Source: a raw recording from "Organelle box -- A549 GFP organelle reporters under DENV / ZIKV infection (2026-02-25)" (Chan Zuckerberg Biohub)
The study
Live A549 human lung adenocarcinoma cells, each well carrying one GFP-tagged organelle marker, were imaged in 3D every 6 h on a spinning-disk confocal in two uninfected wells, a Dengue virus well and a Zika virus well.

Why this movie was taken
It is one of 9 fields from the Zika well (D1) for the marker EDC4, a P-body protein; the collection allows comparison with Dengue (C1) and uninfected (A1, B1) fields. It was not chosen for what it shows and may be uneventful. Left: EDC4-GFP, grey, maximum projection that may miss part of the cells' depth, gamma 0.7, fixed contrast, brightest parts can saturate. Right: label-free phase reconstructed from brightfield, one plane, same field. 0.352 µm per pixel. Only 4 frames, at 0, 6, 12 and 18 h after the first; filming began a few hours after virus was added, dose not given. No channel reports which cells are infected. Cells can move, divide or detach unseen between frames; bleaching, drift and focus are uncorrected. Fields of one well may overlap and are not independent replicates.

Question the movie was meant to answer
In a well given Zika virus, do the EDC4-GFP distribution and the cells' number and shape change over 18 h, and if so how?

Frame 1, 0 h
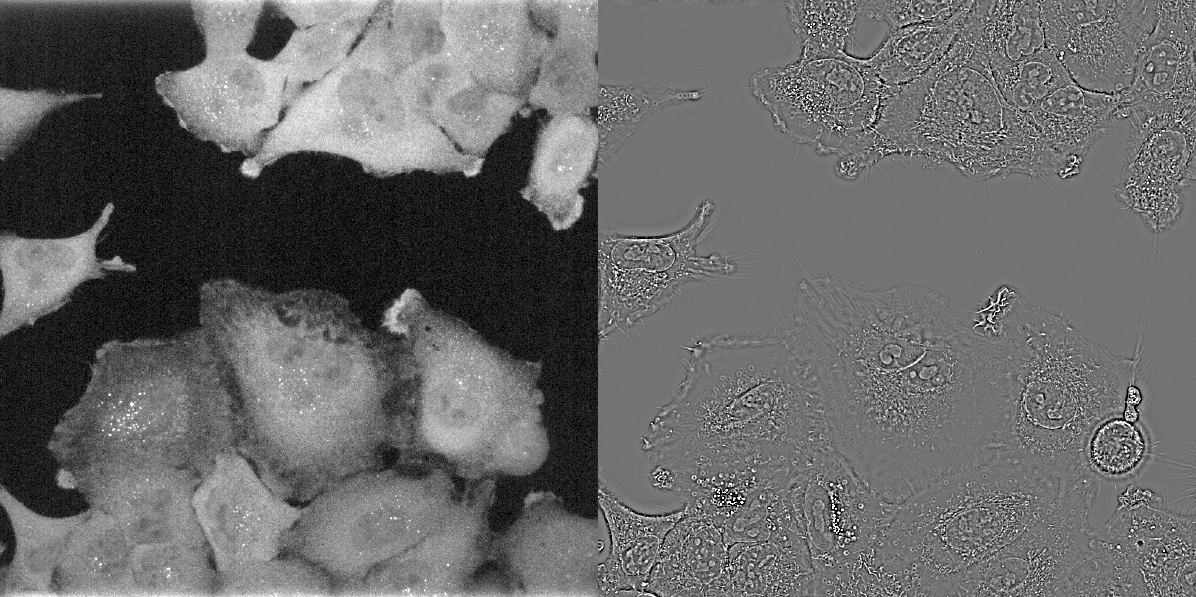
These A549 lung carcinoma cells carry GFP on EDC4, the scaffold that brings the decapping enzyme DCP2 together with its activator DCP1 so that mRNAs can lose their caps and be degraded by XRN1. EDC4 normally divides between a dispersed cytoplasmic pool and P-bodies, RNA-protein condensates that depend on non-translating mRNA. Zika virus replicates its RNA on ER membranes, and its genome can stall XRN1; in other work, flaviviruses have reduced P-bodies or diverted their components. The experiment asks whether that happens here, and whether cells are lost or change shape.

Now, a few hours after virus was added, both EDC4 pools are present: haze fills the cytoplasm, nuclei are mostly dimmer, and many cells hold small puncta, probably P-bodies, often clustered near the nucleus. Their number varies widely between cells, and without an infection marker that cannot be tied to virus. The cells are mostly well spread, in islands bordering open substrate, with visible nucleoli and ruffled edges; the bright ruffles are probably folded, thicker cytoplasm rather than EDC4 condensates. One large cell appears binucleate. A single rounded cell, tethered by thin fibres, could be entering mitosis or detaching. Nothing yet points clearly to viral damage.

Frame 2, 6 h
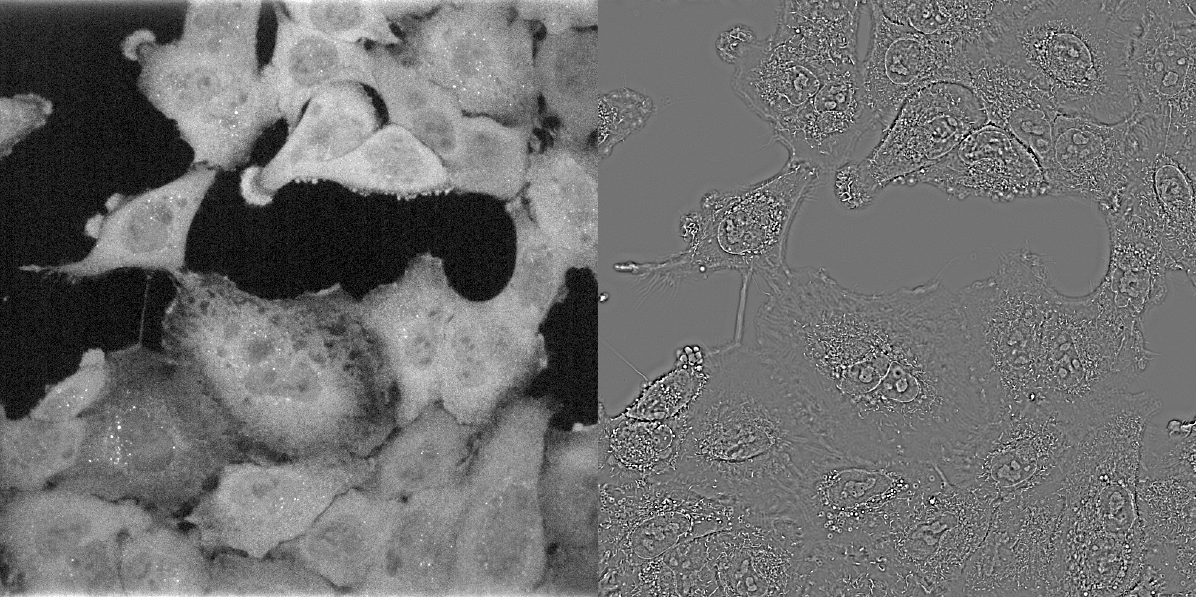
The cells are still healthy enough to migrate, spread and probably divide, and the islands now join around a shrinking gap, with cell cover up from about 59% to 73% of the field. A cell at the right border bridges the upper and lower groups; its smooth concave edge suggests actomyosin tension between adhesions. The rounded cell is gone: two flat cells with intact nuclei now lie side by side nearby, so it may have respread or divided, though detachment is not excluded. In the upper island, a compact pair sits where one broad cell was, and two smaller nuclei lie where the upper-left cell had one large nucleus; both could be daughters.

P-bodies shift only modestly. The binucleate cell keeps roughly as many EDC4 puncta, but its brightest are fainter; its left-hand neighbour still has clear puncta, though fewer bright ones. Increased translation, recent mitosis, focus or virus could contribute. A new feature in the binucleate cell is a round EDC4-poor zone, about 8 µm across, beside its paired nuclei. It is granular in phase and shows no nucleolus or envelope, so it is probably packed organelles rather than a nucleus. Peripheral EDC4-poor patches are more likely thin lamella. Widespread cell death is not evident.

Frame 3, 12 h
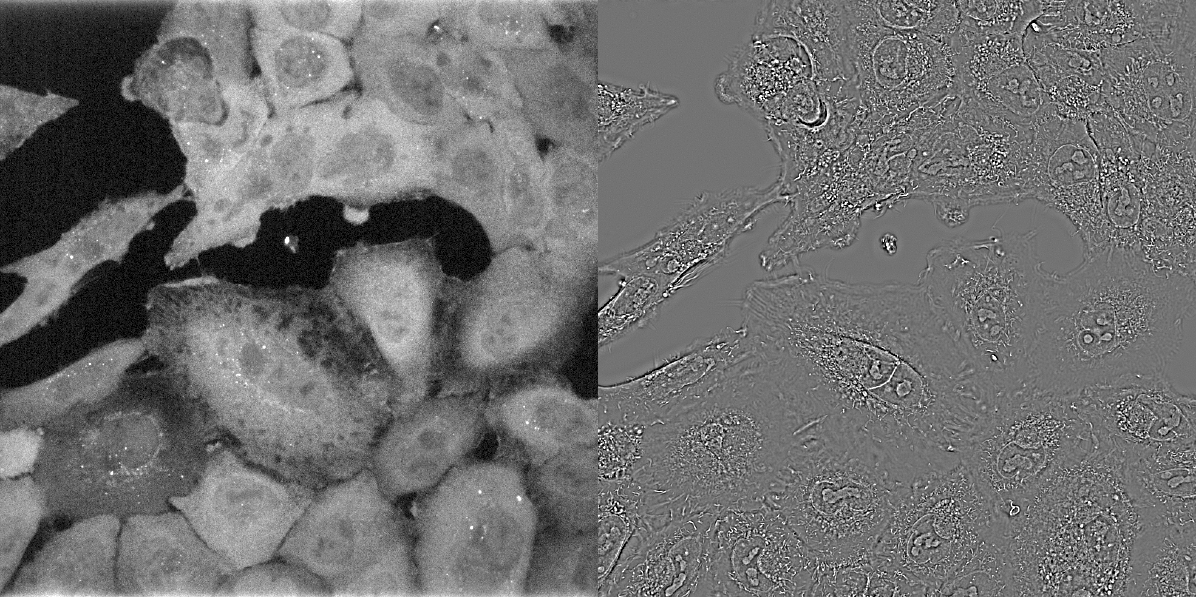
The EDC4 condensates are redistributing, and neighbouring cells diverge. In the binucleate cell the brightest puncta regain their earlier contrast and cluster around the EDC4-poor zone beside its nuclei, now about 11 µm across. The persistence of this granular zone argues against a chance fold, and suggests that packed organelles exclude the dispersed EDC4 while P-bodies collect at its edge. Golgi or centrosomal membranes would fit, as would virus-remodelled ER: in other work Zika gathers ER tubules into a dense perinuclear matrix (PMC7708840). Its left-hand neighbour has fewer bright puncta than before and finer EDC4 granules along the probable nuclear rim. The wedge-shaped cell to the right, probably one of the two adjacent cells seen earlier, shows almost none. Such divergence could reflect translation, cell cycle or infection.

The cells keep migrating: the compact upper pair has probably flattened into the sheet, narrowing the gap. In the binucleate cell, EDC4-poor patches have enlarged on one side, but phase shows no clear vacuoles there, so thin lamella remains plausible.

One upper-left cell now has a coarse granular cytoplasm and EDC4-poor crescents under sharp phase rims, one of them against its nucleus. These are probably fluid-filled vacuoles, an early sign of cell stress, though overlap with a neighbour is possible. An EDC4-bright fragment in the gap could be shed cell material. Most cells remain spread with intact nuclei, so cytopathic effect is not widespread.

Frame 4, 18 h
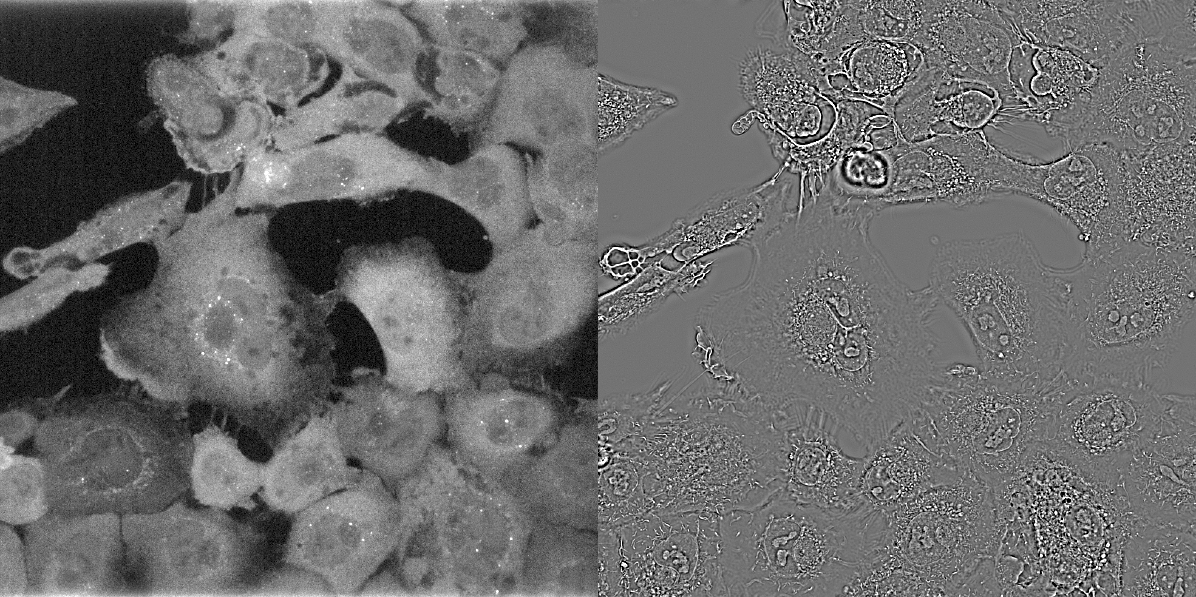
Cells of the upper island are now vacuolating. At least four show smooth, sharply rimmed crescents pressed against the nucleus or perinuclear cytoplasm, holding about half the EDC4 signal of nearby cytoplasm; a cell at the left border has a cluster of rimmed compartments at one end. These are most simply large vacuoles indenting the nuclear region, though some darker slits are gaps between cells. The upper-left cell already had such crescents and remains attached with puncta, so vacuolation need not kill quickly. In other work, Zika swells the ER into vacuoles before paraptosis-like death (PMC6971992). Comparable vacuoles fill many cells in another field of this Zika well at 18 h but were not evident in two uninfected fields or one Dengue field, which favours a viral cause without proving it, as infection is unmarked. A rounded, phase-dense body with clustered EDC4 signal is probably a dying cell or fragment.

The binucleate cell has extended to the upper island but pulled away from its right-hand and lower neighbours, opening substrate crossed by thin strands, probably retraction fibres. Its bright EDC4 puncta now ring the granular EDC4-poor zone beside its nuclei, about 13 µm across, which may be organelle-rich or a viral replication region. Its left-hand neighbour has lost most of its bright puncta and keeps fine granules around its probable nucleus; the right-hand neighbour still shows few. Below, two small, similar cells occupy roughly one cell's former place, possibly daughters.

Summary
EDC4 helps assemble the mRNA decapping machinery and moves between the cytoplasm and P-bodies, whose abundance depends on how much mRNA is not being translated. At 0 h the A549 cells held both pools, with puncta, probably P-bodies, numbering from few to many per cell. By 6 h, migration and spreading had joined the islands around a gap. In the large, apparently binucleate cell, puncta dimmed slightly at 6 h, recovered by 12 h, and by 18 h ringed a granular EDC4-poor zone beside the nuclei, which was first clear at 6 h and widened from about 8 to 13 µm. Its left neighbour instead lost most of its bright puncta, keeping finer granules along the probable nuclear rim. An upper-left cell showed EDC4-poor, sharply rimmed crescents at 12 h; by 18 h at least four upper cells did, probably vacuoles, beside a compact, phase-dense body, possibly dying. Most other cells remained spread, with intact nuclei and nucleoli.

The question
Yes for distribution and shape, with cause unproven. Puncta gather around a perinuclear zone in one cell and fade in its neighbour, with no uniform P-body loss. Cytoplasmic EDC4 signal fell about 17% over 18 h, but also 15 to 17% in two uninfected fields, so bleaching or another non-viral cause suffices. The clearest shape change is late vacuolation, heavy in another Zika field at 18 h and not evident in two uninfected fields or one Dengue field. That favours Zika, but these are few fields from single wells and infection is unmarked. Cell number shows no obvious fall, but was not counted: cell cover rose from 59% to 78% by 12 h, then levelled at 76%, while two uninfected fields kept filling. Cells cross the borders and possible divisions were not caught.

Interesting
1. EDC4 puncta ring an EDC4-poor, granular zone beside the nuclei of the binucleate cell. Similar zones occur in two other fields of this Zika well at 18 h; I found none in two uninfected fields. Zika packs perinuclear ER into a dense tubular matrix around its replication sites (PMC7708840), so this may be one, with P-bodies at its edge; Golgi, centrosome or an out-of-focus third nucleus remain possible. Test by co-staining DCP1A, ER, Golgi, DNA and viral double-stranded RNA.

2. The crescents pressed against nuclei in upper cells, starting in one cell at 12 h, are probably vacuoles. Zika-induced vacuoles derive from the ER and precede paraptosis-like death in other work (PMC6971992). I am fairly confident of vacuoles, less so of their origin; cell-in-cell contacts are less likely. ER-lumen and LAMP1 markers, z-stacks and viral envelope staining would separate these.

3. The apparently binucleate cell keeps closely paired nuclei for 18 h while migrating, with no visible division. Failed cytokinesis or fusion before filming could explain it; a lobed single nucleus is possible. I am moderately confident it is binucleate. DNA and lamin staining would confirm it; frequencies in uninfected wells would test for a viral effect.

